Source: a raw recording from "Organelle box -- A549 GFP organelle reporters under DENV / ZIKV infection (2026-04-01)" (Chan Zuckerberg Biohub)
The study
Live A549 human lung adenocarcinoma cells, each well carrying one GFP-tagged organelle marker, were filmed by spinning-disk confocal, with wells left uninfected or given Dengue or Zika virus. For this marker there are 16 uninfected, 17 Dengue and 17 Zika fields, two wells per condition. Fields of one well may overlap and are not independent replicates.

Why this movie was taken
It is one uninfected control field (well C2) in that collection, for comparison with infected wells; it was not chosen for what it shows. Left panel: GFP-tagged EEA1, an early endosome marker, as a maximum projection that may not span the whole cell depth, reduced in size, gamma 0.7, fixed contrast; the brightest parts can saturate. Right panel: label-free phase of the same field, one plane, reconstructed from brightfield. There is no nuclear, membrane or infection channel. Scale 0.352 µm per pixel. Only four frames, at 0, 6, 12 and 18 h after the first frame; filming began a few hours after virus was added to the infected wells. Cells can move, divide or detach unseen between frames. No correction for bleaching, drift or focus.

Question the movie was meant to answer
Without virus, what do the EEA1 signal and the cells' shape, number and arrangement look like over 18 h, and does any of it change?

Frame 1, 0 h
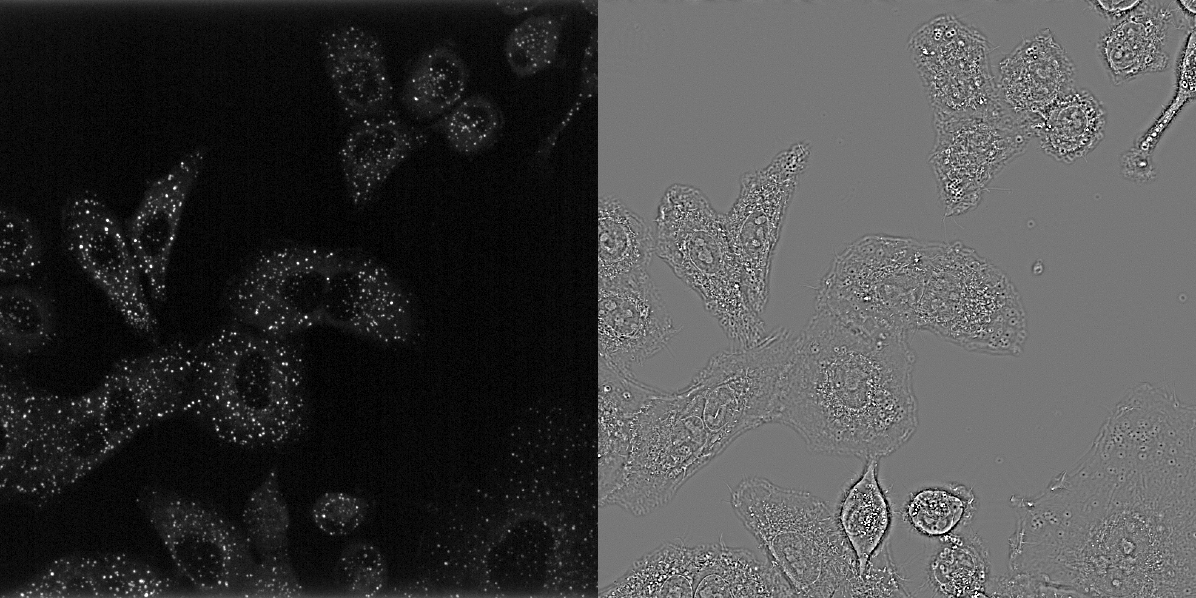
These A549 lung adenocarcinoma cells keep drawing in membrane and cargo through early endosomes, the sorting stations that return receptors to the surface or pass cargo toward lysosomes. EEA1 is known to be recruited to these membranes by Rab5-GTP and the lipid PI3P, and to tether them for fusion, so GFP-EEA1 puncta report tagged endosomes while the haze between them is probably unbound cytosolic protein. Dengue and Zika viruses enter through endosomes, but filming starts hours after virus addition, so the comparison mainly probes later remodelling; this uninfected field shows how much the cells change on their own.

The endosomes are now numerous, small and separate, and in the spread cells they occupy the whole cytoplasm. Nuclei stand out there as dim ovals; the few puncta over them probably lie above or below, superimposed by projection. The two small touching cells of the upper group differ: most of their puncta lie over or beside the nucleus, perhaps because these cells are thick at the centre, or because microtubules carry endosomes inward, as in HeLa cells, where EEA1 vesicles tend to gather near the nucleus (PMC7194439). Endosomes are also more crowded in the tapering end of one elongated cell, perhaps because its cytoplasm narrows there.

The culture is sparse, with small contacting groups and open substrate. Most cells are spread, from compact to one very large, thin cell with dim, scattered puncta. A few spindle-shaped or rounded cells have strong phase contrast, indicating thicker, less spread bodies; one frame cannot separate division, weak attachment or stress.

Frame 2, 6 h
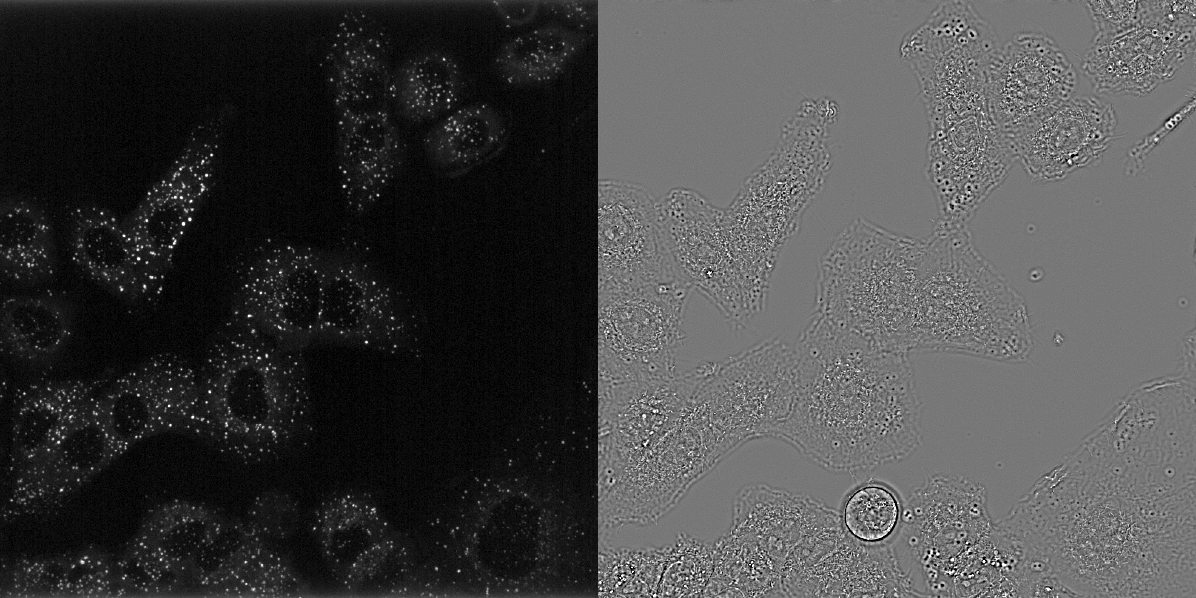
The endosomal network stays dispersed while the cells around it move and change shape, so this much remodelling needs no virus. In the contacting pair, one cell has lost its tapering tail and become compact. The endosomes once crowded there no longer form that cluster, which fits crowding by cell geometry. Its neighbour has extended its free end, and its EEA1 puncta look brighter and larger; endosome fusion or more EEA1 recruitment could do this, but so could a change in cell thickness or focus.

The two compact cells near the lower edge have probably flattened, since spread cells with clear nuclei and scattered puncta now occupy their place. Beside them, a smooth, highly refractile sphere sits where the spindle-shaped cell was, probably the same cell rounded for mitosis, although detachment or death is possible. Its faint EEA1 signal may partly reflect a body rising beyond the projected depth.

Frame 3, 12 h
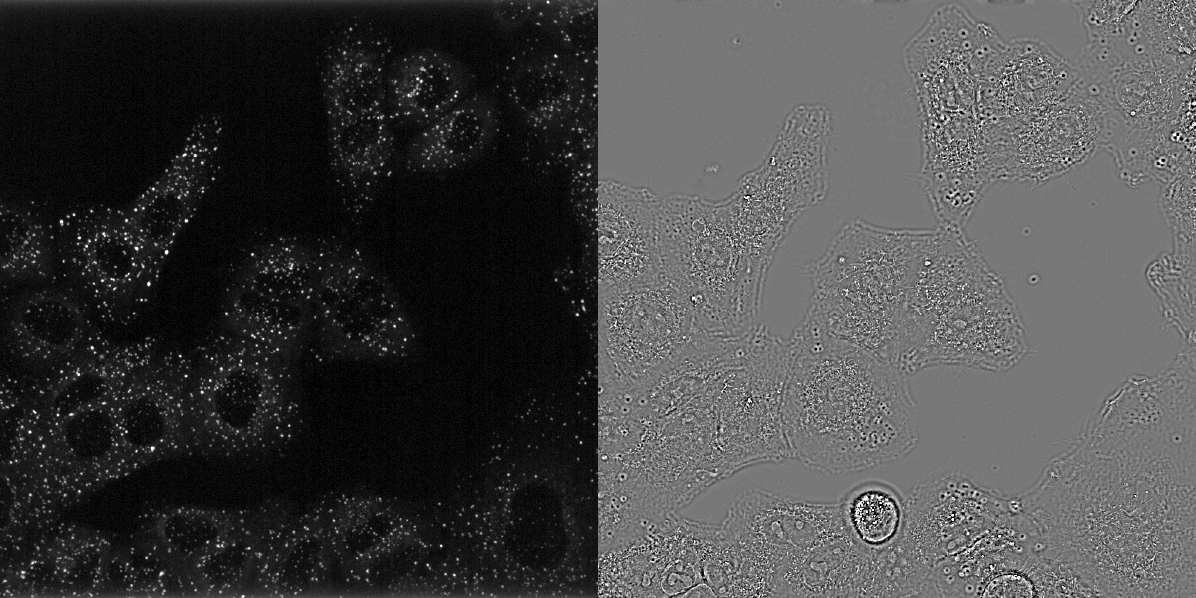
The cells keep spreading and closing gaps, and their endosomes redistribute with the cytoplasm without collapsing into one cluster. In the left group, cells have shifted until three nuclei sit close together, and EEA1 puncta now spread fairly evenly around them, probably as the cells flatten and transport keeps dispersing endosomes. This group now meets the pair above it. More spread cells occupy the upper right, touching the compact cells there; they could have migrated in or come from unseen divisions.

The two joined cells at the centre have changed their nuclei. Each had one rounded EEA1-free area at 6 h; now one holds two separate elongated areas with endosomes between them, and the other a deeply lobed or divided one. Division or nuclear splitting between frames, without complete cell separation, could produce this; so could lobing of a single nucleus. A newly rounded, refractile cell at the lower edge is another candidate for mitosis.

The brighter, larger puncta in the elongated cell have faded, while its compact neighbour now has about three times as many bright ones. That favours reversible changes in endosome fusion, EEA1 recruitment, cell thickness or focus over lasting enlargement.

The refractile sphere remains round but is more granular, and its EEA1 signal is fainter still. Mitosis usually lasts about an hour, so if this is the same cell, my earlier mitotic reading is weakened: death, detachment or prolonged arrest is likelier.

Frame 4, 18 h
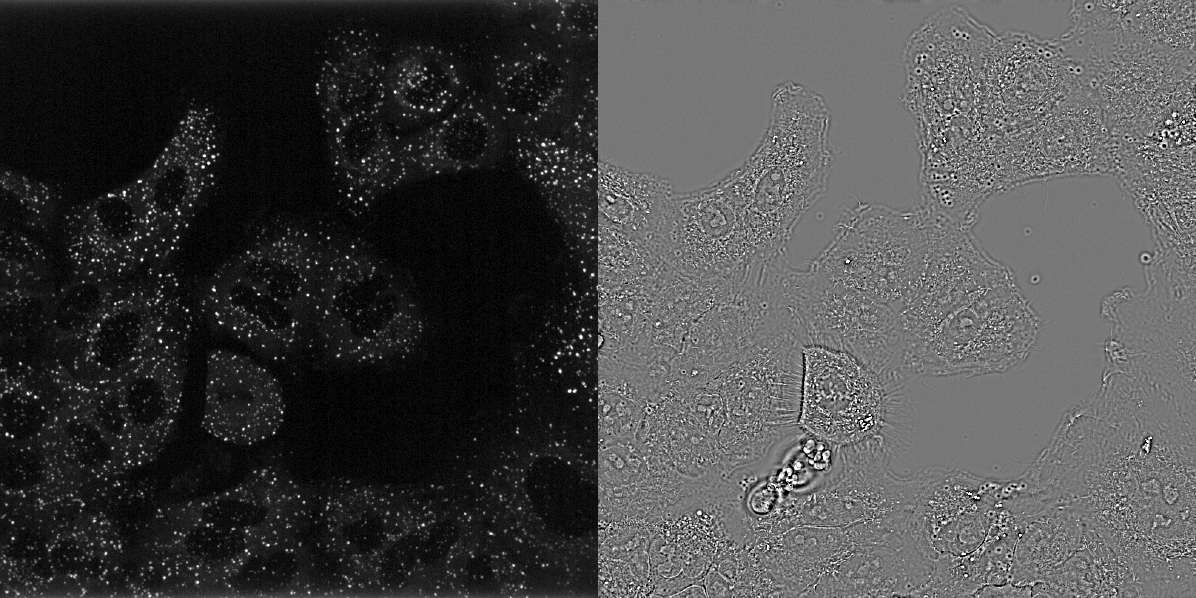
One cell beside the left group has probably entered mitosis. Where a spread cell with a clear nucleus lay, a compact cell now pulls in to about 60% of its former footprint, leaving fine retraction fibres anchored to its surroundings. The clear nuclear oval is lost, leaving a faint dark band across the cell centre, and phase shows a granular bar there inside a smoother zone. This fits condensed chromosomes lined up near metaphase after the nuclear envelope breaks down. The cytosolic GFP-EEA1 haze brightens about as much as the footprint shrinks, so thickening alone could explain it. Its endosomes stay small and scattered. Without a DNA marker, stress-induced retraction remains possible.

The refractile sphere is gone, and a nearby chain of blebs with almost no EEA1 signal is probably its remains, strengthening the case for death. The cell that was round at the lower edge at 12 h is no longer round, and flattened cells occupy its place, which fits completed mitosis or simple respreading. The central pair keeps its divided and lobed nuclear areas, so that change has lasted at least 6 h.

Elsewhere the cells spread thin sheets that join the left and lower groups and narrow the open substrate. The elongated cell regains bright puncta, now packed toward its free end, again favouring reversible change. Probable mitosis, probable death and shifting endosome brightness thus occur here without virus, while general endosome collapse is absent.

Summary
A549 cells sort internalised membrane and cargo in early endosomes. EEA1 is known to bind these through Rab5-GTP and PI3P and to tether them for fusion. GFP-EEA1 puncta therefore report tagged endosomes, and the haze is probably unbound protein. At 0 h, small separate endosomes fill the cytoplasm of sparse, partly contacting cells, but lie mainly over or beside the nucleus in two small upper-group cells. By 6 h, a tapered cell has become compact and its tail cluster of endosomes is gone, while its neighbour extends and carries brighter puncta. By 12 h, those puncta have faded and the compact cell has brighter ones; by 18 h the neighbour regains them, so brightness varies reversibly. Two central cells, each with one rounded nuclear area at 6 h, show divided or lobed ones at 12 and 18 h. Spreading joins groups through 18 h. A refractile sphere persists at 6 and 12 h and is replaced by probable remains at 18 h, when another cell retracts, probably for mitosis.

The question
Without virus, EEA1 stays mostly in small, scattered puncta, with no field-wide loss, dimming or collapse: typical puncta brightness is steady, and puncta per cell-covered area do not fall (all frames). Individual cells do change: puncta brighten and fade in the contacting pair (0 to 18 h), and one upper cell gains bright puncta around its nucleus (12 and 18 h). Cell-covered area rises from roughly 58% to 78% as cells spread and contacts increase. More cells appear, but migration and division cannot be separated. One probable death and one probable mitosis occur, with a second rounded cell at the lower edge at 12 h.

The movie answers partly. Arrangement is clear; cell number and endosome size are not, given four frames, projection and uncorrected bleaching and focus. Two other uninfected fields, one from the same well, also fill in without losing puncta, but three fields from two wells cannot set the normal range.

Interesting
First, one upper-group cell holds its endosomes near the nucleus from 0 h, and its bright puncta increase about threefold by 18 h, to a ring around the nucleus. This could reflect dynein-driven transport, more EEA1 recruitment or a thicker cell centre. I am fairly sure of the pattern, unsure of the cause. Z-stacks with a centrosome marker, then dynein inhibition, would test it.

Second, nuclear form varies without virus. The very large, thin cell keeps a nucleus of about 400 to 540 µm², against about 110 to 250 µm² in measured neighbours; it could be polyploid or senescent, with endosomes diluted over a larger area. The central pair's nuclear areas divide or become lobed between 6 and 12 h, perhaps through division without complete separation. The shapes are clear, the causes speculative. A DNA marker, a membrane marker and senescence staining would help.

Third, the retracting cell at 18 h keeps scattered endosomes while its haze brightens and its nuclear outline is lost. The haze rises about as much as the footprint shrinks, and total EEA1 signal does not increase, so thickening is enough and EEA1 release from membranes is not needed. A central bar in phase makes me fairly confident of mitosis. Minute-scale imaging with a DNA marker and a cytosolic volume marker would settle it.

